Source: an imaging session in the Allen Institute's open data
# Earned water and free water in the upper layers of motor cortex

A mouse had to earn water with one neuron in its motor cortex. Over eleven minutes its performance slipped until it was failing on most trials. Then it succeeded 36 times in a row. This looks like a moment of insight, but the neuron was no more active than at the start. The water spout had begun creeping towards the mouth by itself.

The change makes the session informative. Normally the neuron's burst, the spout's arrival and the drink come together. Here there were bursts with water, bursts without water and water without bursts, so the surrounding cells could show which they follow. Only a little of their activity went with the chosen neuron. More went with the animal's circumstances. Nearly all the cells fell quiet during drinking, their response to a new trial halved late in the session, and two cells that dominated the sample before the task were mostly quiet during it.

## The circuit and the task

The 22 recorded cells lay about 125 micrometres deep in primary motor cortex, at the top of layer 2/3, in a male mouse nearly nine months old. Pyramidal neurons in this layer excite one another and send a strong projection down to the output neurons of layer 5. The mouse's excitatory neurons made the calcium indicator GCaMP6s, which was imaged about 19 times a second. Activity is given as ΔF/F, the fractional rise in brightness, so a value of 1 is a doubling. An "event" is a calcium transient of at least 0.5 that stands clear of the noise. It probably reflects several spikes.

On each trial the spout withdrew and a tone sounded. Whenever one cell, the conditioned cell, brightened past a threshold, the spout stepped closer, with a delay of about 50 milliseconds. The brighter the cell, the faster the steps. Nine steps within ten seconds brought it into position, and a lick then released water. The mouse completed 83 trials in 19 minutes and was rewarded on 60. About four minutes of activity were recorded beforehand.

The rig also gave one to four seconds of blue light after every trial. The protocol calls this photostimulation, but its target is not recorded, so an optogenetic effect on the cells or on learning cannot be excluded.

In other mice this task is typically learned within tens of trials. The conditioned cell's response roughly doubles by trial 40 while most of its neighbours change little (Daie and colleagues, 2026, preprint). This session took a different course. Everything below comes from this one mouse unless another source is named.

## Success rose while the conditioned cell did not

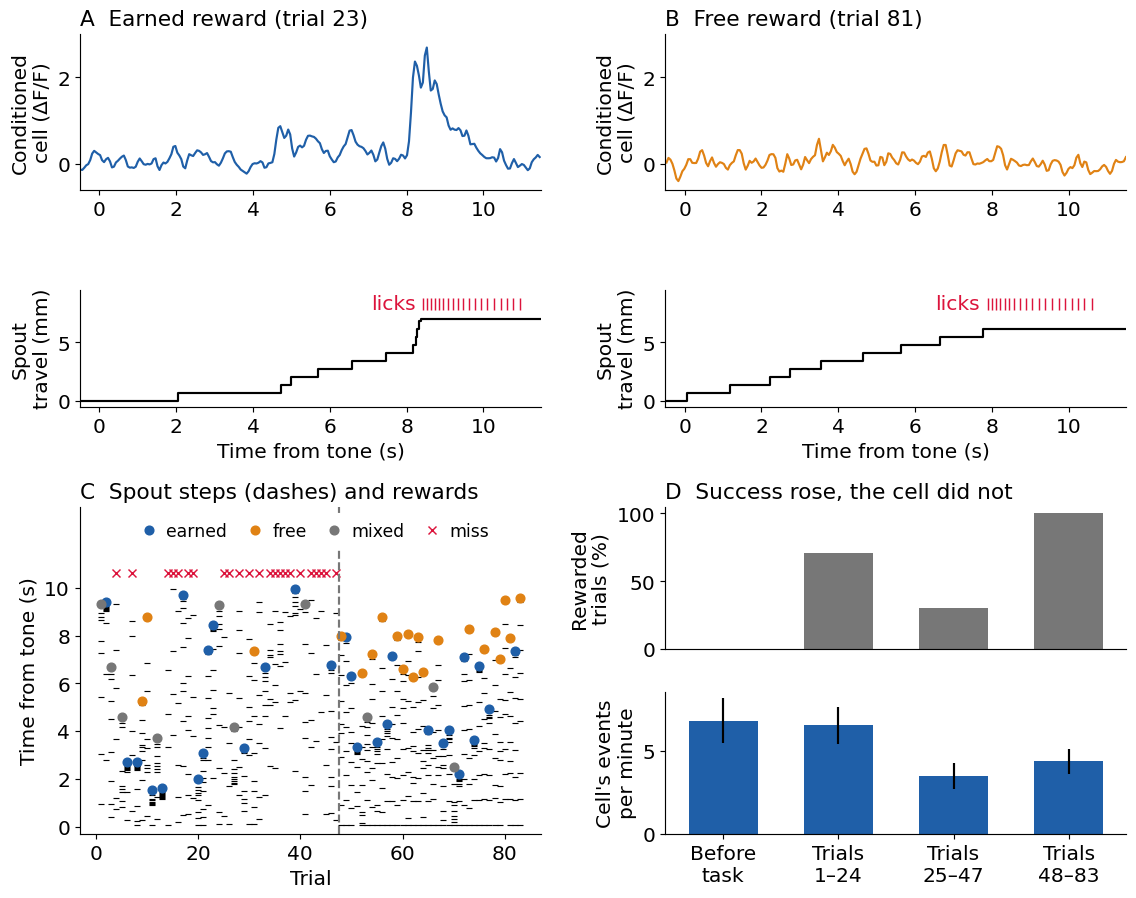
The mouse won 17 of the first 24 trials, 7 of the next 23 and all of the last 36. The conditioned cell produced 6.8 events a minute before the task, and 6.5, 3.5 and 4.4 a minute in those three stretches. Its largest events, above a ΔF/F of 2, went from 2.7 a minute to 0.7 and then 1.3. Counting only the time when the spout could move, its bursts (events above 1.2) came at 4.4, 1.8 and 4.0 a minute. The cell flagged during the bad stretch and at best regained its starting level.

From trial 48, for a reason that is not recorded, the spout advanced about once a second even when the cell was silent. Of the late steps, 48% had no threshold crossing just before them, against 16% earlier, and these unprompted steps came a steady 1.05 seconds apart. That pace covers the distance just inside the time limit. On 14 of the last 36 trials the cell produced no event at all between tone and arrival. Under the ordinary rule its activity would have won about 16 of the 36. Allowing for a gradual 17% dimming of the cell raises that to roughly 23, about the same share as the rule yields for the opening trials.

The rewards therefore fall into kinds. In 29 "earned" rewards, a burst carried the spout over the last stretch, and water followed its onset by a median of half a second. In 21 "free" rewards, 18 of them late in the session, the cell stayed near baseline as the spout arrived. Ten more lay in between.

Why the cell did not learn is a guess. Its feedback was poor from the start. The threshold sat so near the noise that only 46% of steps in the first 47 trials coincided with real calcium transients, and the threshold was moved four times during the session. Once the spout crept, a burst could only shorten the wait, from a median of 7.8 seconds to 4.3. A circuit that learns from the link between its activity and reward had little to work with.

## Bursts were rare, and the neighbours gave no warning

Activity was sparse throughout the sample. The typical cell had 4.2 events a minute, with a range across cells of 0.9 to 8.2, and spent under 5% of the time above a ΔF/F of 1. For 37% of the task no cell was above that level. The median event reached 1.3 and the largest 11. The median correlation between two cells was only 0.04. Since these cells were picked by hand, the layer as a whole is probably quieter still.

The conditioned cell was ordinary in these respects. Its bursts peaked about 0.4 seconds after onset and fell by half in another 0.8 seconds. It did not respond to the tone, which is one of the criteria by which such cells are chosen (Daie and colleagues). It produced 6.1 events a minute while the spout could move and 6.6 a minute in the pauses after failed trials, when firing was useless.

Nor did the other cells announce its bursts. In the second before a large event, their joint activity told that moment from a matched moment in other trials with a score of 0.52 on held-out data, where 0.5 is chance and 1 is perfect. In the second after, the score was about 0.7. The drive for a burst presumably comes from cells that were not sampled, and 21 neighbours could easily miss a build-up elsewhere in the circuit.

## One neighbour followed the burst and another the spout

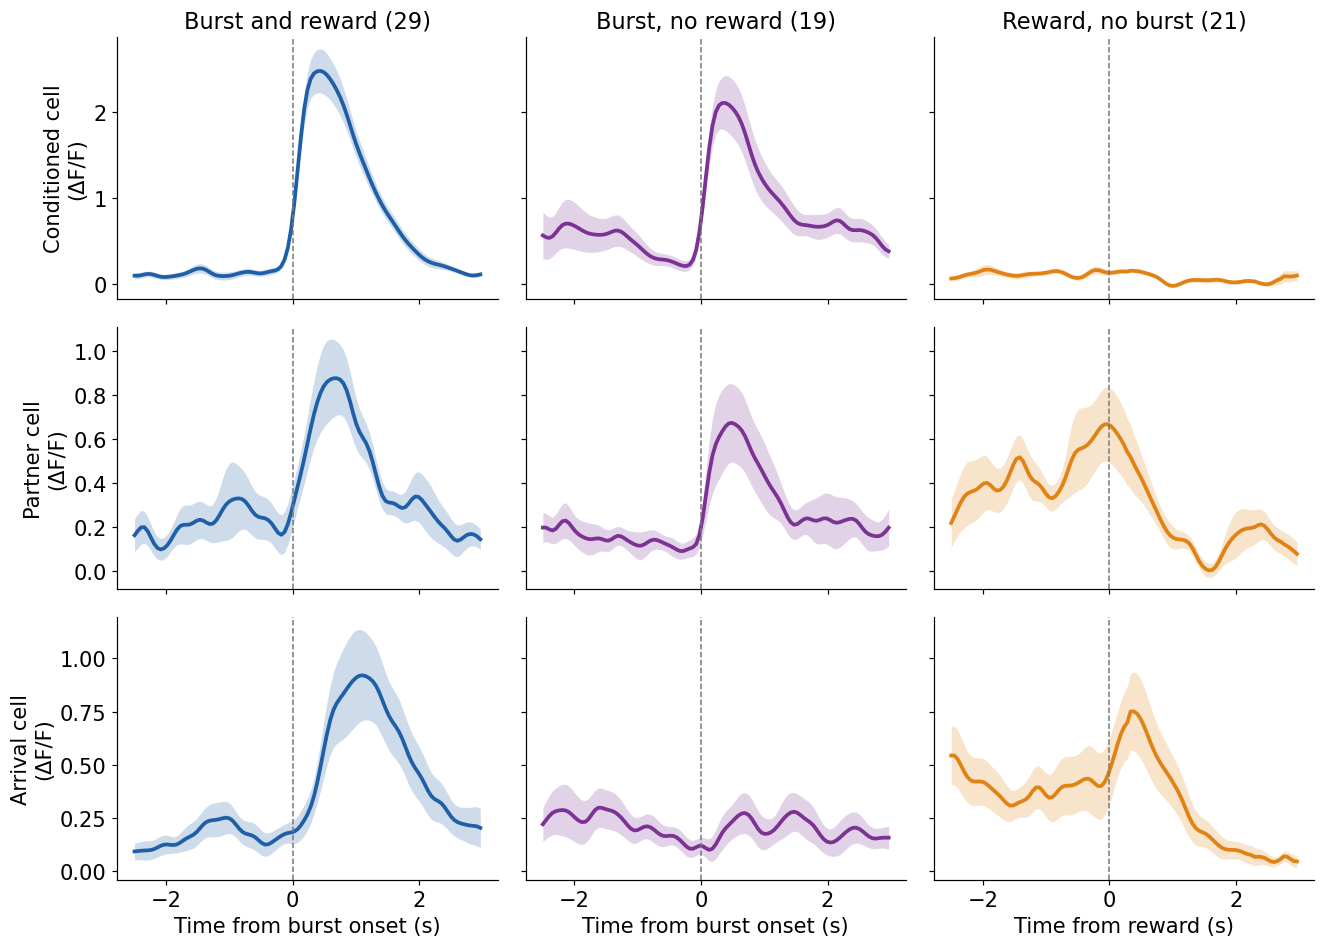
Nineteen bursts brought no water, most of them because they came between trials. Together with the free rewards, they separate cells that accompany the conditioned cell from cells that report its consequences. The figure shows the clearest example of each, with means and standard errors.

The "partner" cell joined 14 of 29 rewarded bursts and 8 of 19 unrewarded ones, where chance would give one in ten. Its average rise was the same in both cases, 0.48 and 0.45, and lagged the conditioned cell by only 0.05 to 0.15 seconds. It was not the same neuron seen twice. The two signals shared almost no noise, and the partner was also active during slow approaches while the conditioned cell was silent. Shared input is the simplest explanation, though a direct connection is possible.

The "arrival" cell rose by 0.49 after rewarded bursts and by only 0.02 after unrewarded ones. It lagged the conditioned cell by about 0.35 seconds, which puts its rise near the moment the spout reached the mouth. Before free rewards it was already active during the slow approach, and its further rise on arrival was smaller and unreliable. It probably receives sensory input about the approaching spout, or takes part in the mouse's reaction to it.

Across the other 21 cells, an average of 3.0 began an event within half a second of an earned reward, against 1.5 for a free one. The difference held within the late trials alone (p = 0.005). It is tempting to read this as a signal of the animal's own agency. But the spout covered its last step in about a tenth of a second on earned rewards and about a second on free ones. A fast approach may pack together activity that a slow one spreads out. Over a window starting three seconds before the water the totals were similar, 6.6 and 6.5 events, although ordinary waiting would supply about 5.6 of either. Some of the apparent teamwork around the conditioned cell may therefore be a response to the spout that the cell has just moved.

## Drinking quieted nearly every cell

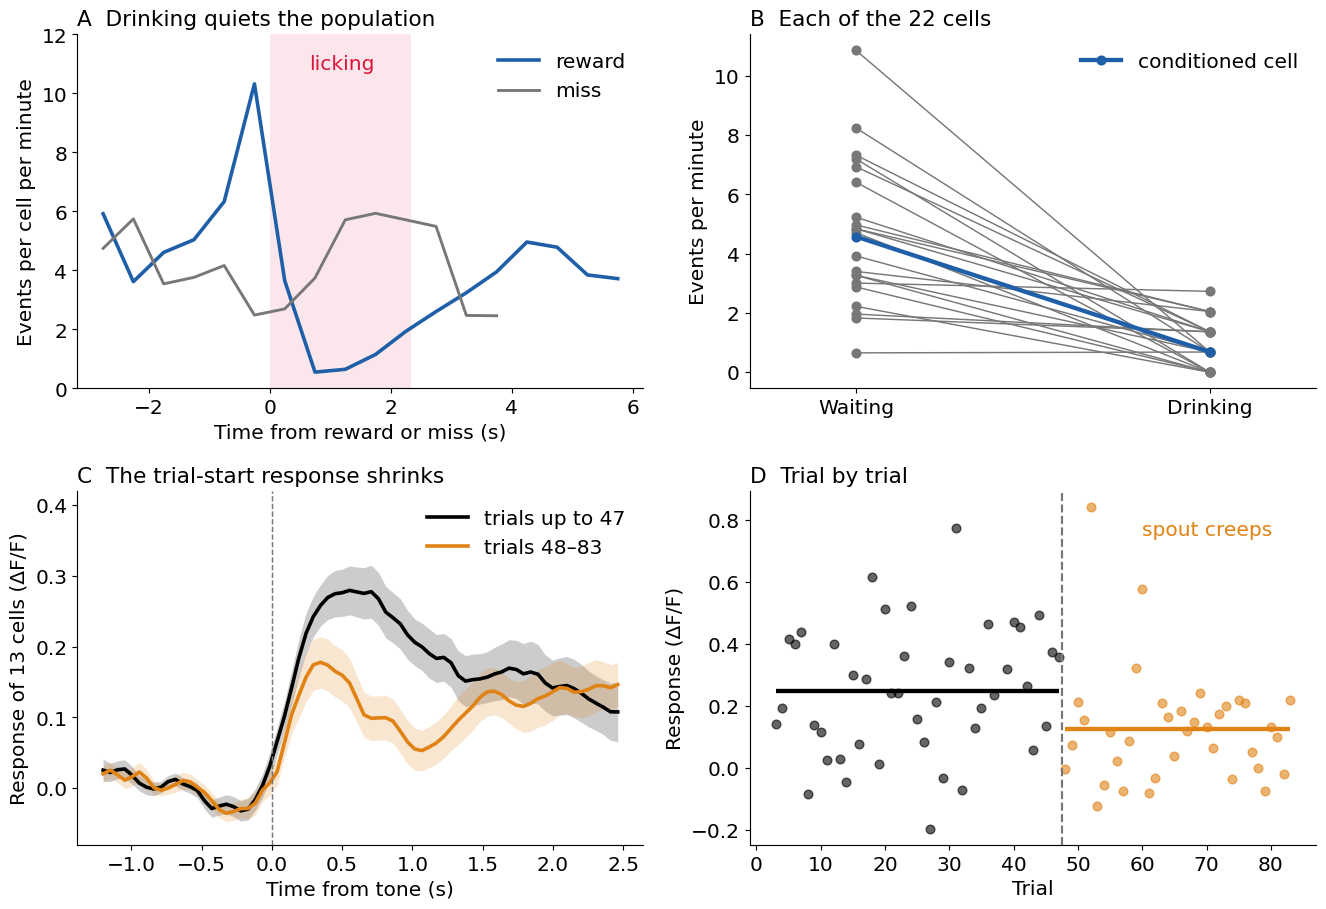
The most widely shared signal was a pause (panels A and B). The mouse drank in stereotyped bouts of about 17 licks over 2.3 seconds, slowing from nearly ten licks a second to under six. Activity peaked just before the first lick and then collapsed. In the body of the bout, 0.75 to 2.25 seconds after the water, the cells produced 1.0 event each per minute, against 4.7 while waiting for the spout. All 60 bouts together held 31 events, where chance predicted about 137. The rate fell in 21 of the 22 cells, and by more than half in 17. It recovered about four seconds after the reward.

The cells were not simply spent after firing. They also paused after free rewards, and cells that had been quiet as the spout arrived managed only 0.6 events a minute, against 3.6 after similar quiet spells during the wait. The blue light came on only after this window. Misses brought no such pause, at 5.1 events a minute, although there the light came on at once. The brain did move slightly more during licking, but typically by half a micrometre, far too little to hide a cell body. Even the largest events, which would be hardest to lose, became six times rarer.

Tongue and jaw movements have their own territory in the lateral part of frontal cortex (Mayrhofer and colleagues, 2019). The cells here behaved as though they serve something else, which stops while the mouse drinks. They may lose their drive if the limbs and whiskers go still, or they may be actively inhibited. Calcium signals from excitatory cells cannot distinguish the two.

## The response to a new trial halved late in the session

Thirteen of the 22 cells brightened at the start of a trial, though the weakest of these responses may include the glow of surrounding axons and dendrites. The response began just before the tone, so the withdrawal of the spout probably contributed. Each of the 13 gave a distinct event on only 6 to 25% of trials, so a different handful marked each start.

Their mean response was 0.24 over the first 24 trials and 0.25 over the next 23, with no sign of habituation. In the creeping phase it was 0.13 (p = 0.002; panels C and D). The drop can be placed only roughly, between trials 42 and 62, a span that includes the start of the creeping. The average response shrank in nine of the 13 cells and nearly vanished in several.

Fading of the signal is an unlikely cause. Activity before the tone was much the same, and the responses of five cells that fired at earned rewards slipped only from 0.57 to 0.50. The unbroken run of wins does not explain it through the previous trial's outcome, since early responses were equal after wins and after misses.

One reading is that this activity reflects the mouse readying itself to act, and that the mouse stopped bothering once waiting was enough. The change happened only once, however, so waning thirst or a late habituation could have coincided with it. The spout also now took its first step just after the tone, which altered the stimulus itself.

## Two cells dominated before the task and then fell quiet

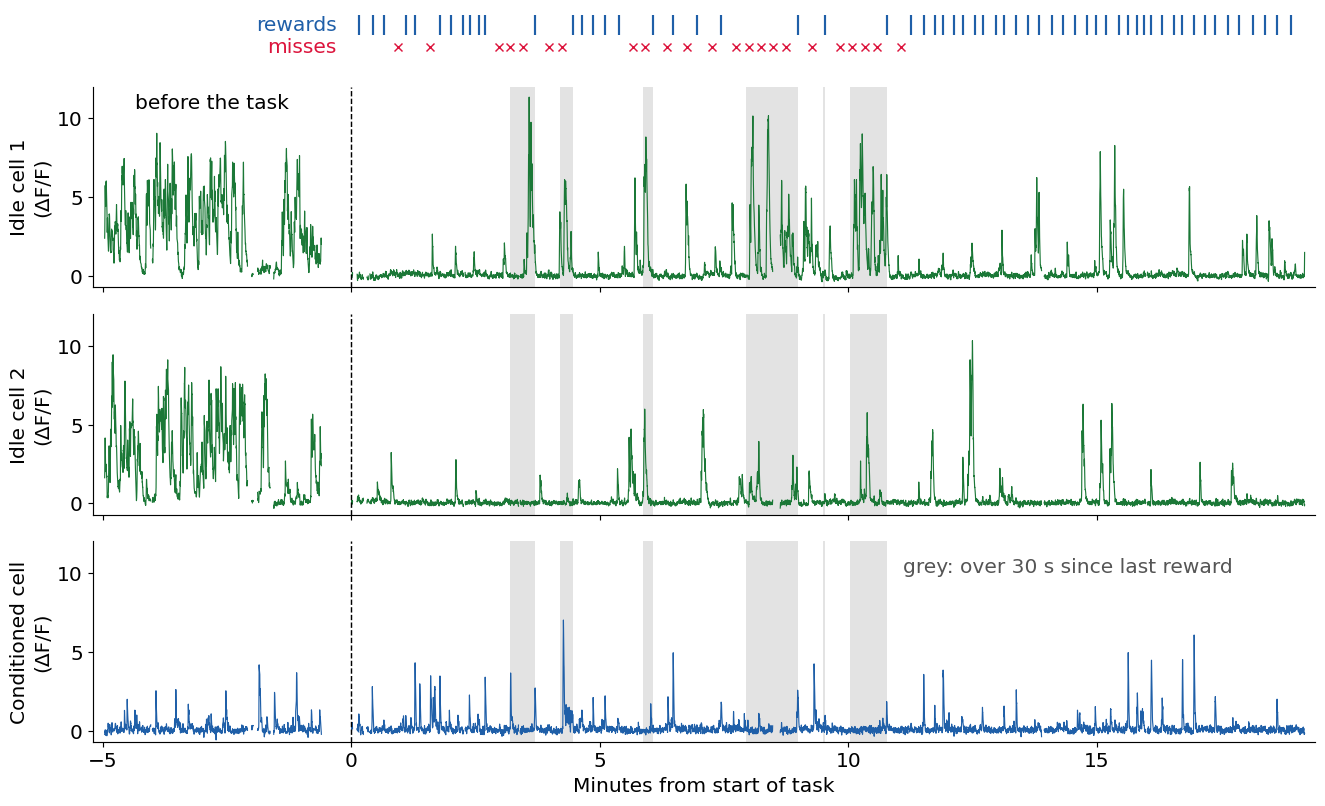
Before the task, two cells were almost continuously active, which may be why they were picked. They were above a ΔF/F of 1 for 78% and 68% of the time, and together supplied 63% of the summed activity of all 22 cells. In the first three minutes of the task each was active for about 2% of the time, and over the whole task for 15% and 7%. The other twenty cells hardly changed their average rate, from 4.1 to 4.3 events a minute. The two "idle" cells had not drifted out of focus, because their largest events during the task were as large as before.

The first idle cell came back when the mouse was failing. It was active for 10% of the time between 4 and 30 seconds after a reward, but for 55% of the time once more than 30 seconds had passed without one (p < 0.001). It returned in each of the five longest dry spells, and in four of them it subsided with the next reward. The contrast held within the bad middle stretch alone, at 16% against 59%, so it was not a slow trend across the session.

The second idle cell did not track dry spells (9% against 12%), and it had already begun to quieten in the last minute before the task. The two were only weakly correlated with each other, at 0.27 before the task and 0.14 during it. A single arousal signal is therefore unlikely to account for both.

Behavioural state is known to push individual motor cortex neurons in opposite directions. In layer 5, some cells fire less during movement because their membrane potential fluctuates less, while others receive extra drive that depends on noradrenaline (Schiemann and colleagues, 2015). The idle cells may be superficial counterparts of the first kind, with the first cell marking moments when the mouse disengaged. They could also be tied to a resting posture. In either case, the cells that were most conspicuous before the task were a poor guide to the circuit at work.

## One cell marked where the spout had stopped

As activity returned after drinking, one cell seemed to remember how the water had come. It was active 3.5 to 5.5 seconds after 12 of the 29 earned rewards and after none of the free ones. But a strong burst left a physical trace. In 21 earned rewards it drove the spout 0.7 to 0.8 millimetres beyond the usual stopping point, where it stayed until the next trial. No other reward overshot. The two example trials in the first figure show the difference.

The cell followed the overshoot. All 12 of those responses came after one, and its mean signal after overshoots was 0.61. After the eight earned rewards that stopped in the usual place it was 0.10 (p < 0.001), much like the 0.08 after free rewards. Only two of the 39 rewards without an overshoot drew a response. Among the overshoots, the size of the conditioned cell's burst made no difference. The blue light, which overlapped this period, lasted equally long with and without an overshoot. When the spout withdrew for the next trial the cell's signal fell from 0.71 to 0.19, making it the only cell to dim reliably at the start of a trial.

The first idle cell leaned the other way, returning after only 1 of the 21 overshoots but after 17 of the other 39 rewards.

These patterns were not predicted and rest on few trials. The likeliest explanation is touch, or the mouse's reaction to it. In the published version of this task the spout carries a pole that the whiskers can feel (Daie and colleagues), and a spout parked closer may keep stimulating the face once licking ends. A difference of less than a millimetre was enough to mimic a memory of having earned the water.

## What the session suggests

These superficial motor cortex cells fired rarely and mostly independently, and the chances of their firing shifted with what the animal was doing: resting, starting a trial, meeting the spout or drinking. Even so, trial events and spout position predicted only about 2% of a cell's moment-to-moment variation on average, and 13% at most. The conditioned cell never stood out from that background, even as the success rate reached 100%. No record of body movement or pupil size was available, so words such as "idle" and "disengaged" are interpretations. What the session does show is that the unbroken run of rewards depended on the creeping spout, and that the changes in the cortex during that run were not the growth in the conditioned cell's activity that marks learning in this task.

## Sources

Daie and colleagues (2026), Functional reorganization of motor cortex connectivity during learning, bioRxiv, PMC12991118.

Mayrhofer and colleagues (2019), Distinct contributions of whisker sensory cortex and tongue-jaw motor cortex in a goal-directed sensorimotor transformation, Neuron, PMC6859494.

Schiemann and colleagues (2015), Cellular mechanisms underlying behavioral state-dependent bidirectional modulation of motor cortex output, Cell Reports, PMC4451462.

